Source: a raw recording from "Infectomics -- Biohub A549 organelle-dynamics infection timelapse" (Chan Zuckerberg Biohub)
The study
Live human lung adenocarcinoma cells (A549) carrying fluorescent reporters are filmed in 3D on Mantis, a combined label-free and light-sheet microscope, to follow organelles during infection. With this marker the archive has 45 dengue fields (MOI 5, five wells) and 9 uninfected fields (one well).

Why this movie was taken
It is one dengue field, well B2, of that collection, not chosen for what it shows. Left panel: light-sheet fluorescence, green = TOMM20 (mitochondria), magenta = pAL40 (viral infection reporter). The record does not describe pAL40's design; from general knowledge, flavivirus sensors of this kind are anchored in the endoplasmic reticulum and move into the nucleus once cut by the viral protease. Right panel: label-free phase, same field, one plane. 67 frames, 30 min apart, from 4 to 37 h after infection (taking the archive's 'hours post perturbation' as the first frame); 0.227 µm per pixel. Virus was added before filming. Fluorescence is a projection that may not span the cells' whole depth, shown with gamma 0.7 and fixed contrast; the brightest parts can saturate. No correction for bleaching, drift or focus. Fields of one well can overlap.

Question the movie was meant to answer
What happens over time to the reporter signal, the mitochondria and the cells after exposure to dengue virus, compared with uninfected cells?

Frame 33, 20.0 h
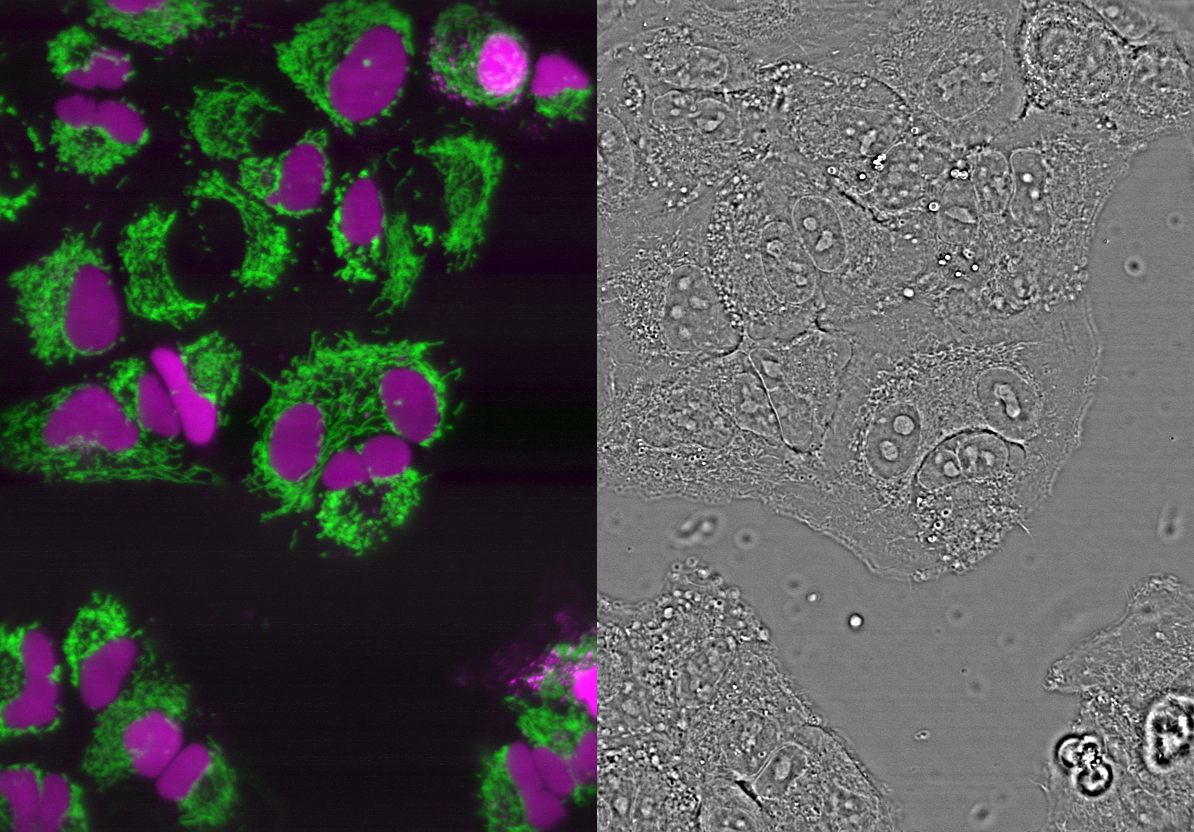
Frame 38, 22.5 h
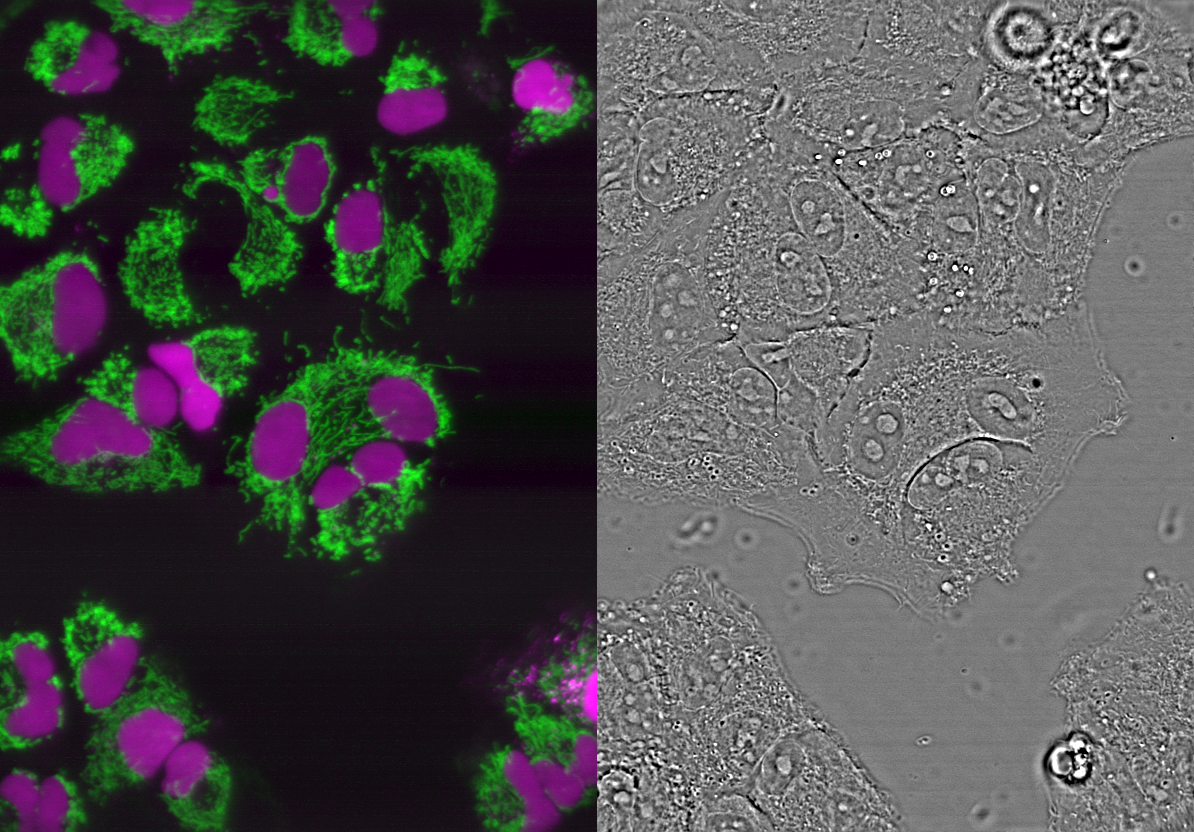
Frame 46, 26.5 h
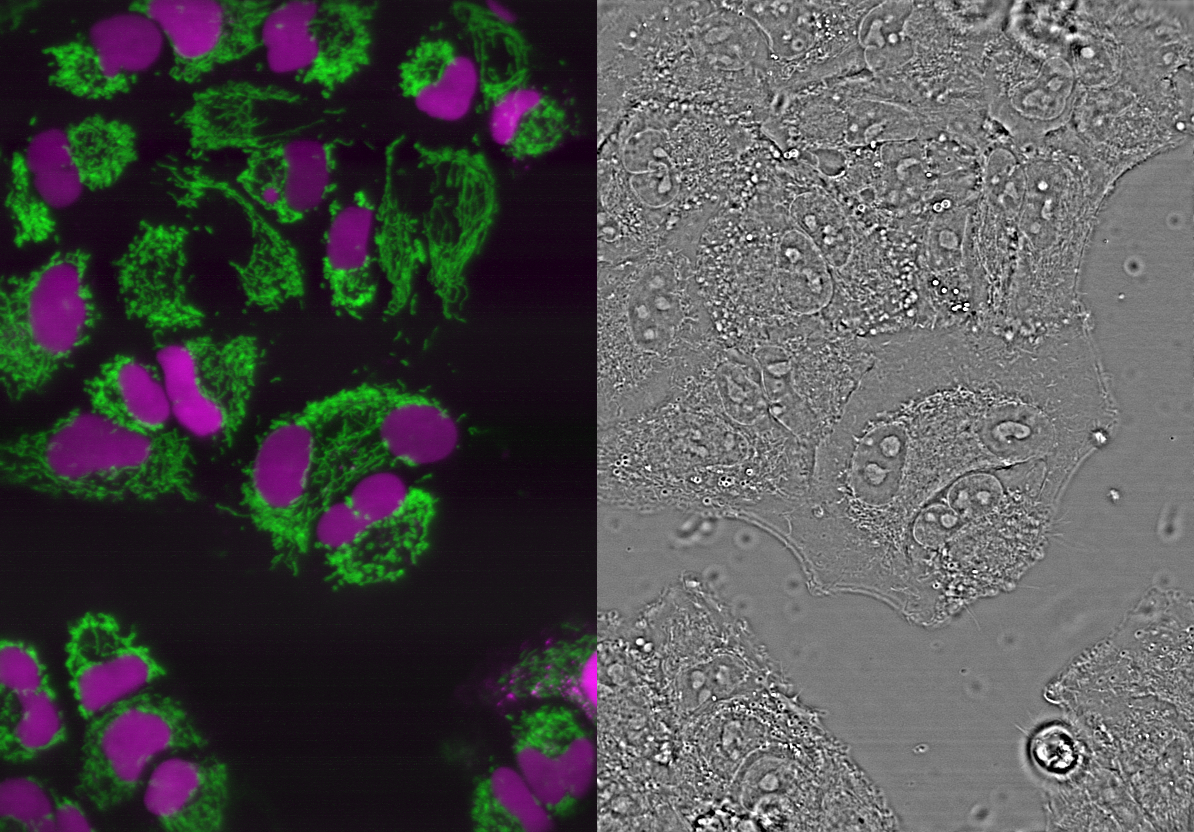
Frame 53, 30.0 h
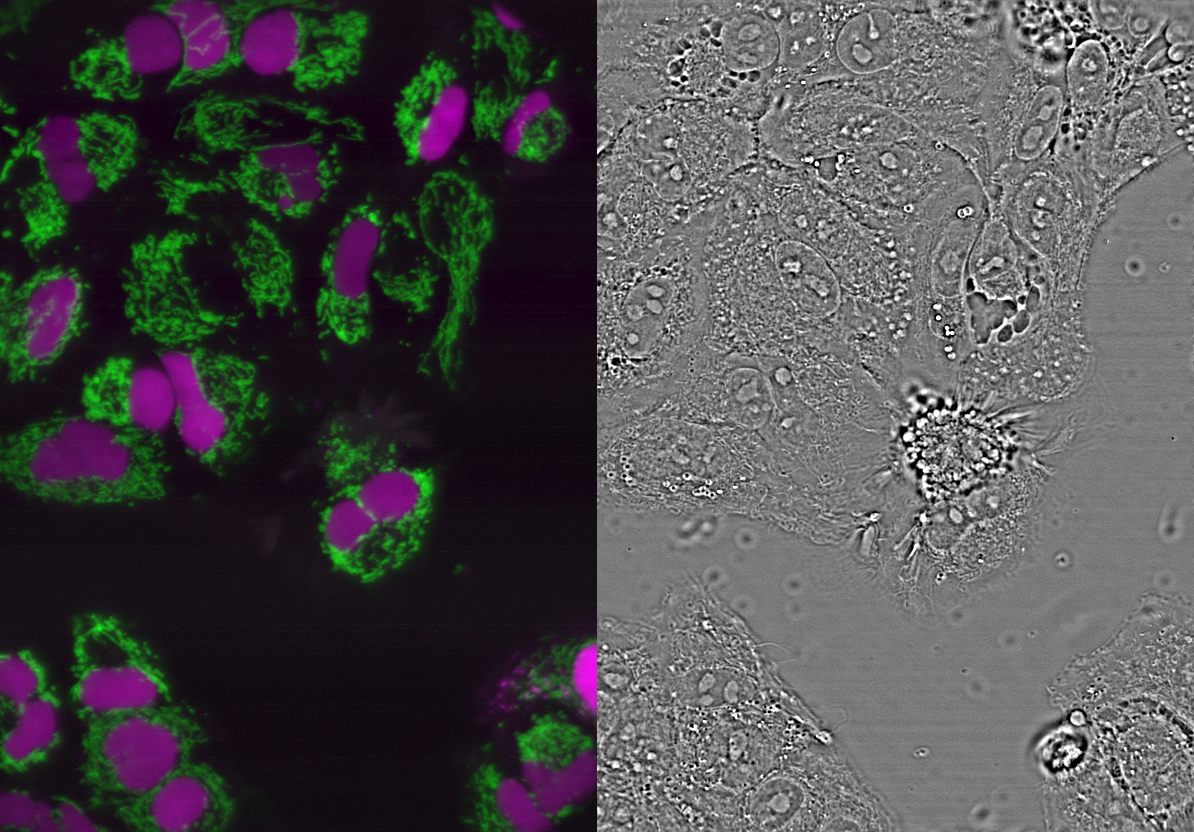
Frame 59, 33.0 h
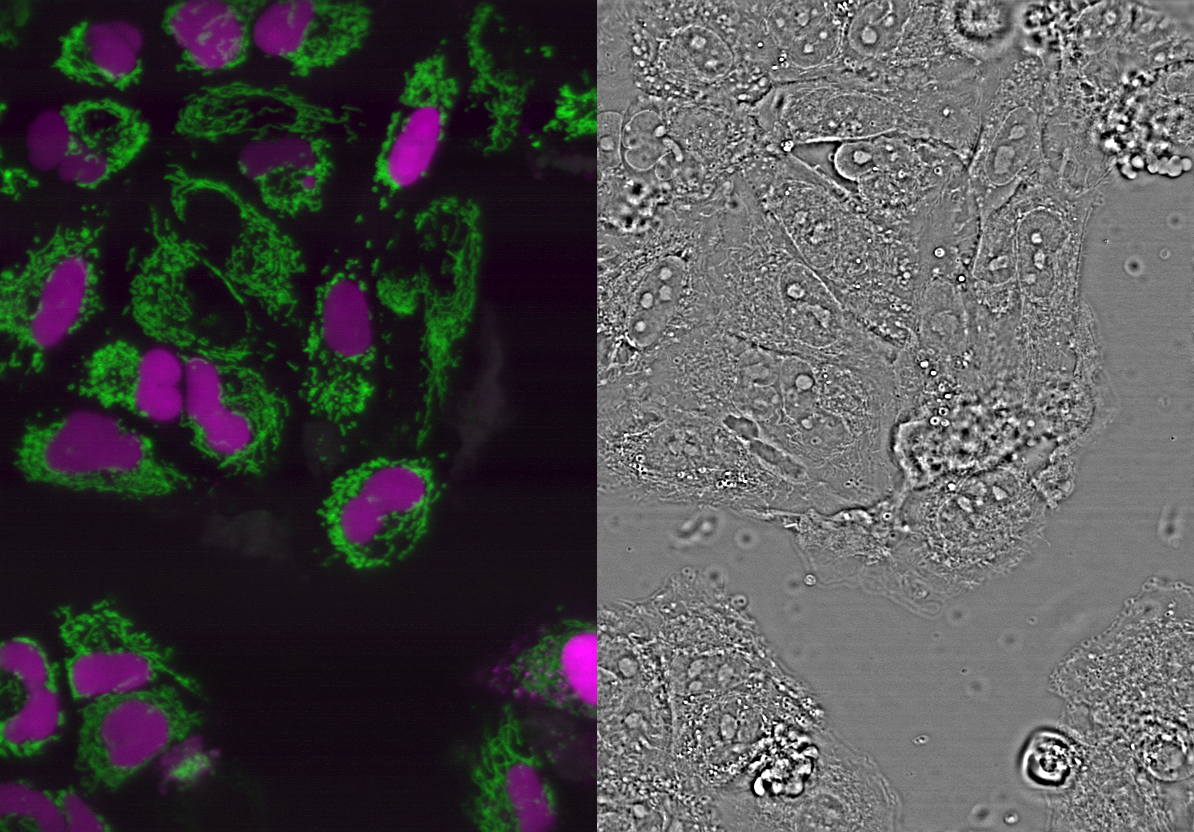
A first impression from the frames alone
Round mitochondria-free zones form beside filled nuclei. Seen: from about 19-20 h, TOMM20 in several reporter-positive cells curves around a round empty zone next to the nucleus. It is clear in the dumbbell-nucleus daughter near 20.5 h, in its sister at 28.5-33 h, in the former blebbed cell at 19-29 h, and in the upper-left lobed cell at 33-34 h, just before that cell vacuolates and its mitochondria separate into pieces. Established: flaviviruses build dense ER-derived replication compartments, often near the nucleus, and the normal centrosome-Golgi area can also exclude mitochondria. Inference: these zones may be label-free shadows of viral membrane factories, which would make TOMM20 exclusion a readout of later infection, hours after the protease signal.

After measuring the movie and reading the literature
Mitochondria-poor pockets beside nuclei of dengue-exposed cells
In 2 of the 5 dengue-exposed lung cells named by the first reader, mitochondria clearly curve around a pocket beside the nucleus, but similar pockets occur in uninfected cells and nothing filmed shows what fills them.

What the pockets contain could not be tested: there is no ER, viral, Golgi or centrosome marker, and no 3D stack. The test that could be run, comparison with uninfected cells, was mixed.

The appearance itself is real in some cells. Of the five cells named, two show a clear pocket. In the former blebbed cell TOMM20 at the centre falls to one tenth of the surrounding peak at 17.5 h; the lower-left top cell shows a ring at 22.5-24.5 h, though its later measurements disagree. The dumbbell daughter is partly depleted, its sister marginal, and the upper-left case is a reporter-filled nuclear lobe followed by vacuoles. Onset is earlier than stated, by 15.5-17.5 h in the blebbed cell.

Both other dengue movies opened contain similar pockets. In A4 one appears at 11.5 h, just after a rounded, probably mitotic stage, and stays for hours beside an indented nucleus. This would suit a rebuilt centrosome-Golgi region.

Uninfected cells, from one well, have pockets too: 4 of 14 strict detections were scored true blind, against 24 of 60 in dengue, or 9 of 19 after removing a detection bias from filled nuclei. With one rule for both groups, all late pockets overlap: 14.2-17.2 per 10,000 µm² in dengue, 9.6-16.7 in controls. Fully closed ones are commoner late in three of three dengue fields (4.1-5.8, 81 detections) than in three of three controls (2.6-2.8, 49 detections). Yet one control reaches 4.1 in mid-movie, cells recur between frames, hits were not checked by eye, and late vacuoles or sparse mitochondria could create closed holes. The projection may also leave out mitochondria above or below.

The nearest known result is a toroidal juxtanuclear viroplasm in ZIKV and DENV2, tied in ZIKV to the centrosome, Golgi and a bean-shaped nucleus (PMC8699624). Perinuclear ER compartments are also known for DENV (PMC10754076). Against the first reader's inference, in WNV-infected A549 cells mitochondria reportedly gather onto the clustered vesicles (PMC13288479).

My reading is the normal mitochondria-surrounded centrosome-Golgi-ER region, about 45%, with viral ER enlargement at 35% and vacuoles, lobes or gaps at 20%. TOMM20 exclusion as an infection readout is not supported yet. What remains new is a live view in dengue-exposed A549 cells, which eight searches did not turn up. Staining ER, NS3 or dsRNA, GM130 and pericentrin, with nuclei labelled in controls, would decide it.

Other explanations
1) Virus-remodelled ER fills or enlarges the pocket (about 35%). For: the closed-pocket excess above; DENV2 toroidal viroplasm (PMC8699624) and DENV perinuclear compartments (PMC10754076). Against: total late pockets overlap (dengue 17.2, 17.1, 14.2; control 9.6, 16.7, 16.1); closed pockets in mid-movie control A2_002000 (4.06) equal late dengue A4 (4.07); presence at 11.5 h, while mature DENV viroplasms were reported at 48 h in another cell type; WNV-infected A549 mitochondria reportedly condense onto the replication vesicles (PMC13288479). No marker.
2) Vacuoles, nuclear lobes, gaps from sparse or fragmented mitochondria, or projection depth (about 20% for the clear pockets). Seen in the upper-left cell and in automatic hits on vacuolated cytoplasm. It may also produce the late closed-pocket excess, since that detector does not separate juxtanuclear pockets from other holes.
3) Detection bias from reporter-filled nuclei. Shown to be large: 60 dengue versus 14 control detections with magenta nuclei allowed to close rings, 19 versus 14 without.

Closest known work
Nearest: PMC8699624 (passages opened): ZIKV makes a toroidal juxtanuclear viroplasm with a bean-shaped nucleus, centrosome and Golgi MTOC closely associated; DENV2 forms similar toroidal viroplasms. Same: position, roundness, nuclear indentation. Differs: SNB19 cells, ER and viral markers, DENV maturity at 48 h; no mitochondrial exclusion in the passages retrieved.
PMC10754076 (passages opened): ER converges into perinuclear main replication compartments (50-300 µm² in ZIKV, rising from 16 h); DENV also. Differs: ER marker, HeLa in the live series, no mitochondrial result in the passages.
PMC13288479 (passages opened): WNV/ZIKV vesicles cluster at the MTOC in A549 inside a vimentin cage; in WNV, mitochondria condense and colocalise with them by 30 h, the opposite direction.
PMC9640912 (passages opened): ER-anchored DENV reporter enters the nucleus from about 8 h with rising perinuclear ER signal; no mitochondrial marker.
Left as new: only a live TOMM20 view of such pockets in dengue-exposed A549 cells, contents unknown.

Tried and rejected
First hole detector: missed the dumbbell daughter; several hits were gaps; not used. Looser detector: 325 versus 174 hits, many noise or gaps; not used. First blind set failed on sample size. Blind green-plus-phase scoring, one scorer, of 74 strict detections: 24 of 60 dengue and 4 of 14 control judged true (40% versus 29%); with nuclear closing disallowed, 9 of 19 versus 4 of 14. Pool biased and cells repeat. Ratios in hand-picked control mitochondrial masses (0.31-0.98) overlap the dengue cells, but control nuclei were unmasked. Same-rule detector, all values per 10,000 µm² early/mid/late: total, main 11.5/14.3/17.2, B4 12.4/13.6/17.1, A4 10.0/11.7/14.2, controls 10.3/10.4/9.6, 10.8/15.7/16.7, 18.1/12.8/16.1; closed, main 1.0/4.2/5.8, B4 2.2/2.5/4.4, A4 2.2/2.9/4.1, controls 2.1/4.1/2.6, 2.6/1.5/2.8, 3.2/0.9/2.7. Hits were not validated by eye, cells recur between frames, and no significance test was made.

